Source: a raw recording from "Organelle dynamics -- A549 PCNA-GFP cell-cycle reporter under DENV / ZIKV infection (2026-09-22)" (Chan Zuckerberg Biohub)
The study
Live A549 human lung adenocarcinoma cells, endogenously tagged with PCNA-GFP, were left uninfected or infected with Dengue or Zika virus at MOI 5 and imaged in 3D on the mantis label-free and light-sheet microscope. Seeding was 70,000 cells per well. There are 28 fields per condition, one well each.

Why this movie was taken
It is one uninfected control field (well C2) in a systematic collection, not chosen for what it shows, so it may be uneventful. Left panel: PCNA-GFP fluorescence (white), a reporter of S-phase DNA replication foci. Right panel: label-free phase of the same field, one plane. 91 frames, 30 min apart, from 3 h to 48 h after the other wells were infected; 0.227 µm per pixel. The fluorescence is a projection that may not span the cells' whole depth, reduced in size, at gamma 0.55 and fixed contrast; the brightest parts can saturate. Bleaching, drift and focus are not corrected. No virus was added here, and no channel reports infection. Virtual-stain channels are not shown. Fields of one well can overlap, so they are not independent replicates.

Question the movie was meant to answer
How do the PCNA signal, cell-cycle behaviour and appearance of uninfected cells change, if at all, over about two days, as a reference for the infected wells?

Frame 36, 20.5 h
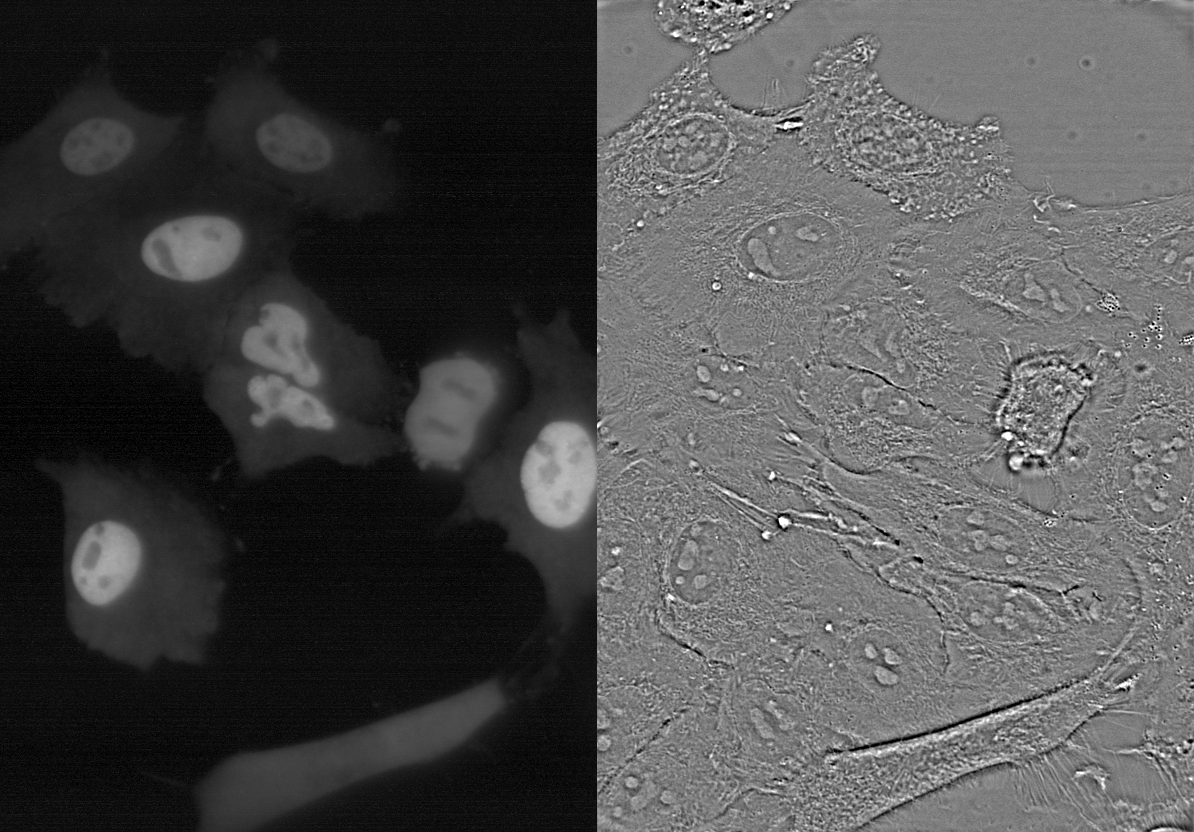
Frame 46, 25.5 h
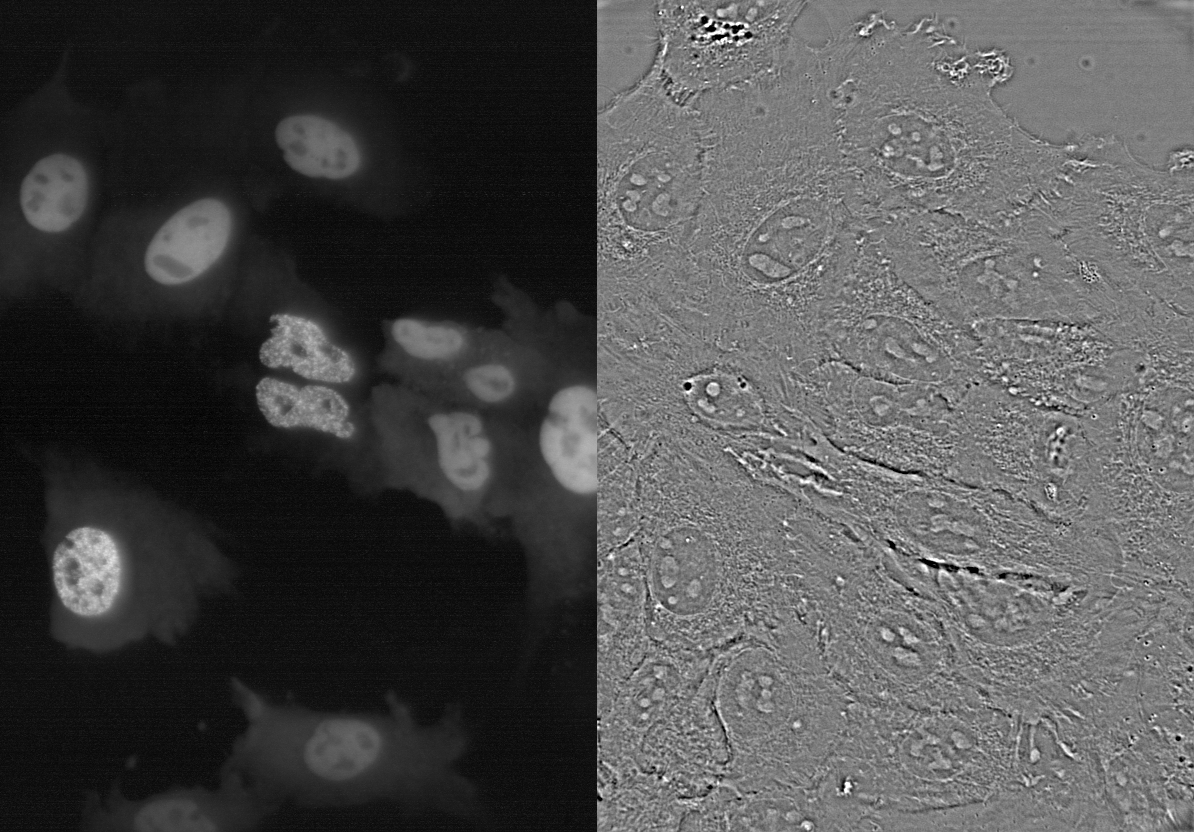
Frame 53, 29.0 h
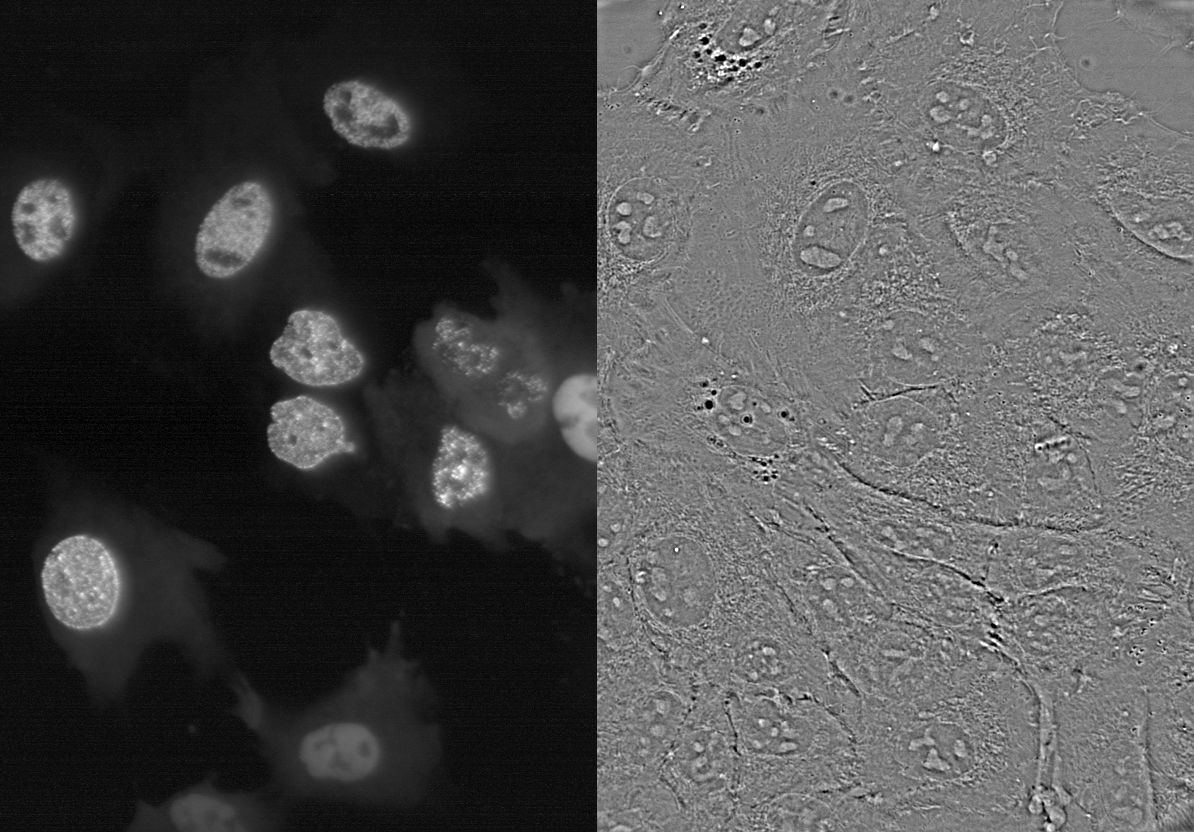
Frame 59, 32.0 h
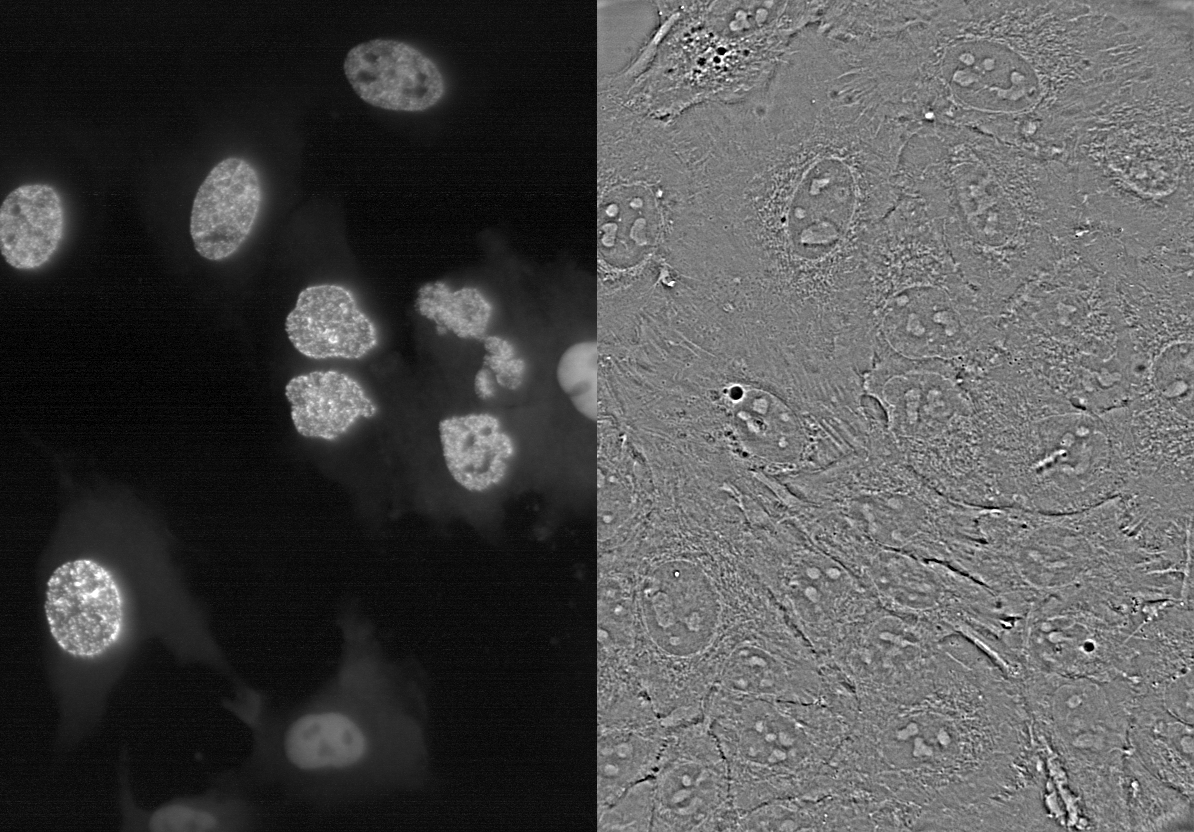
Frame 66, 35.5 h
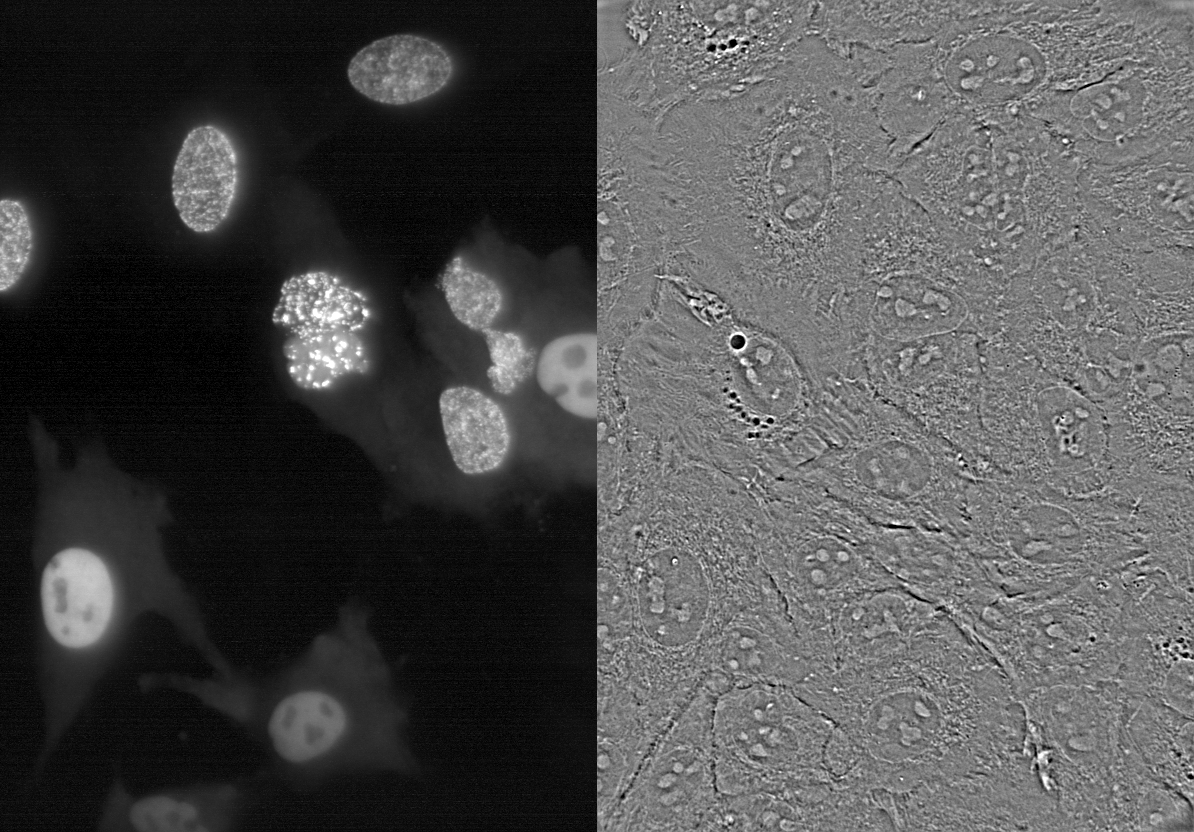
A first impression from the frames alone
Nuclei lose PCNA to the cytoplasm late in G1, then start replication before refilling. Seen: at 26.5-27.0 h both bodies lose almost all PCNA contrast while the cell stays spread, about 6 h after its birth. Contrast returns partly by 28.0-28.5 h. At 29.0 h foci stand out although the surrounding nucleoplasm is no brighter than the cytoplasm, and the bodies refill only by about 31 h. Its sister keeps its nuclear PCNA throughout. Inference: the envelopes ruptured in interphase and resealed, and S phase began with a depleted free nuclear PCNA pool. Both bodies leaking together suggests a shared trigger such as compression, or that the bodies are joined. Origin firing with little soluble PCNA could stress replication, and the cell's later defects fit that.

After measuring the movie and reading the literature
Leaky cell nucleus still starts DNA copying on schedule
In one uninfected cancer cell with a misshapen two-part nucleus, the replication protein PCNA appeared to leak into the cytoplasm about two to three hours before DNA copying began, yet copying started and ended within about half an hour of its non-leaking sister cell.

What would prove rupture, an NLS or envelope marker or the z-stack, is not available, so rupture is inferred. What is seen concerns one cell and its sister.

The cell is a daughter of a mother with a lobed nucleus. It carries its DNA as two large bodies that look connected; its sister has one lobed nucleus. About six hours after birth, still flat, it loses most nuclear PCNA contrast. Body B falls from N/C 3.8 to 1.7 between 26.0 and 26.5 h, body A from 4.4 to 2.6 to 1.55 by 27.0 h, while the sister stays near 4.8. Ten other nuclei change by no more than about 18%, so bleaching or a global intensity change did not make it. The cytoplasm brightens and nucleolus-like bodies stay in place in phase. Against this, the cell total falls 4% to 19% depending on the baseline subtracted, so the projection may hide some signal. Projection alone is unlikely, since it would not brighten the cytoplasm.

Nuclei refill about halfway by 28.5 h. Clear foci appear at 29.0 h in both bodies and the sister, with faint specks in the leaky cell one frame earlier. Gaps between foci are then 1.3-1.5 times cytoplasm in A and about equal in B, against 3.6-4.4 in the sister. Blur raises gap values, so these are upper bounds. The observation is confirmed, slightly overstated for A.

The inferred harm is not supported. Foci end around 42.5 h in both cells, the leaky one at most about a frame later. They enter mitosis one frame apart, and the sister too ends with a bilobed nucleus, so later defects cannot be assigned to the leak. DNA damage was not measured. Whether the trigger was compression or a connection between bodies is untested; the connection is visible, compression is not.

Similar leaks appear in 2 of 4 other uninfected fields of this well, once each: clear in 0061, weaker in 0030. None repeats S-phase entry with a depleted pool. Infected wells were not examined, so nothing is claimed about them, except that such leaks occur without virus.

Spontaneous, repaired rupture is known; the nearest opened paper is PMC4962089 in lamin-deficient cells, with similar accounts in PMC7529418 and PMC5527285. What remains new is a single sister-matched case of S phase starting on time with little free nuclear PCNA. It is worth a targeted search in the other fields, not a general claim.

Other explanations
1. Bodies moved out of projected depth or focus (about 6%). For: projection may not span the cell; cell total falls up to 19% with baseline subtracted. Against: cytoplasm rises; both bodies drop; 10 other nuclei stay at 0.88-1.18.
2. Regulated export or altered transport without rupture (about 6%). For: no envelope marker. Against: abrupt, asynchronous between bodies, sister unaffected.
3. Flattening of nuclei lowering projected contrast (about 3%). For: B elongates at frames 48-50. Against: cytoplasm rises and A drops too.
4. For the low gaps at 29.0 h only: free PCNA drawn onto chromatin rather than leaked (about 20%). For: loading begins then. Against: cytoplasm rose in the same interval; sister kept bright gaps.
5. Foci are damage foci (under 5%). Against: same onset, progression and end as the sister.

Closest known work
Nearest, opened in passages: PMC4962089. Spontaneous transient ruptures in LMNA-knockout MEFs, NLS reporter, mean recovery half-time 54 +/- 44 min, fast and slow classes. Same: interphase leak and refill. Differs: lamin-deficient mouse cells; the passages returned show no PCNA or S-phase timing.
PMC7529418 (passages): review; spontaneous ruptures in about 8% of osteosarcoma cells, and 23 of 151 lamin-deficient MEFs over 50 h, most repeated. Same: spontaneous, repeated, repaired. Differs: NLS-GFP.
PMC5527285 (passages): actomyosin-driven rupture in dysmorphic cancer nuclei; gamma-H2AX similar in replicating and non-replicating cells. Differs: phosphatase depletion, no S-phase onset.
PMC10329659 (passages): laser-induced rupture in glioblastoma, repair depends on cell cycle. Differs: induced.
Abstract only: PMC8928808 (high curvature favours rupture), PMC6910827 (ruptured micronuclei replicate aberrantly).
Left as new: one sister-matched case of S phase starting on time with the free nuclear PCNA pool near cytoplasmic level. Whole papers were not read, so absence is provisional.

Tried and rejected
My first statement that the cell total is conserved within 5% is withdrawn: it depends on baseline (4-19%). The automatic screen gave 45 candidates in five movies; viewed as strips, most were mitoses or cytoplasm fragments. It recovered the known event, but it would miss leaks in S phase and low-contrast nuclei, so 2 of 4 is not a rate. Tracks of 10 or more frames: 21 main, 29 in 0061, 26 in 0010, 20 in 0047, 27 in 0030; these are track segments, not cells. The side nucleus itself dims 0.358 -> 0.341 between frames 47 and 49, far less than A or B. Local minima failed in B. A possible late-S leak over a dim lobe (frames 77-79) was not measured. Discs in other movies are rough.

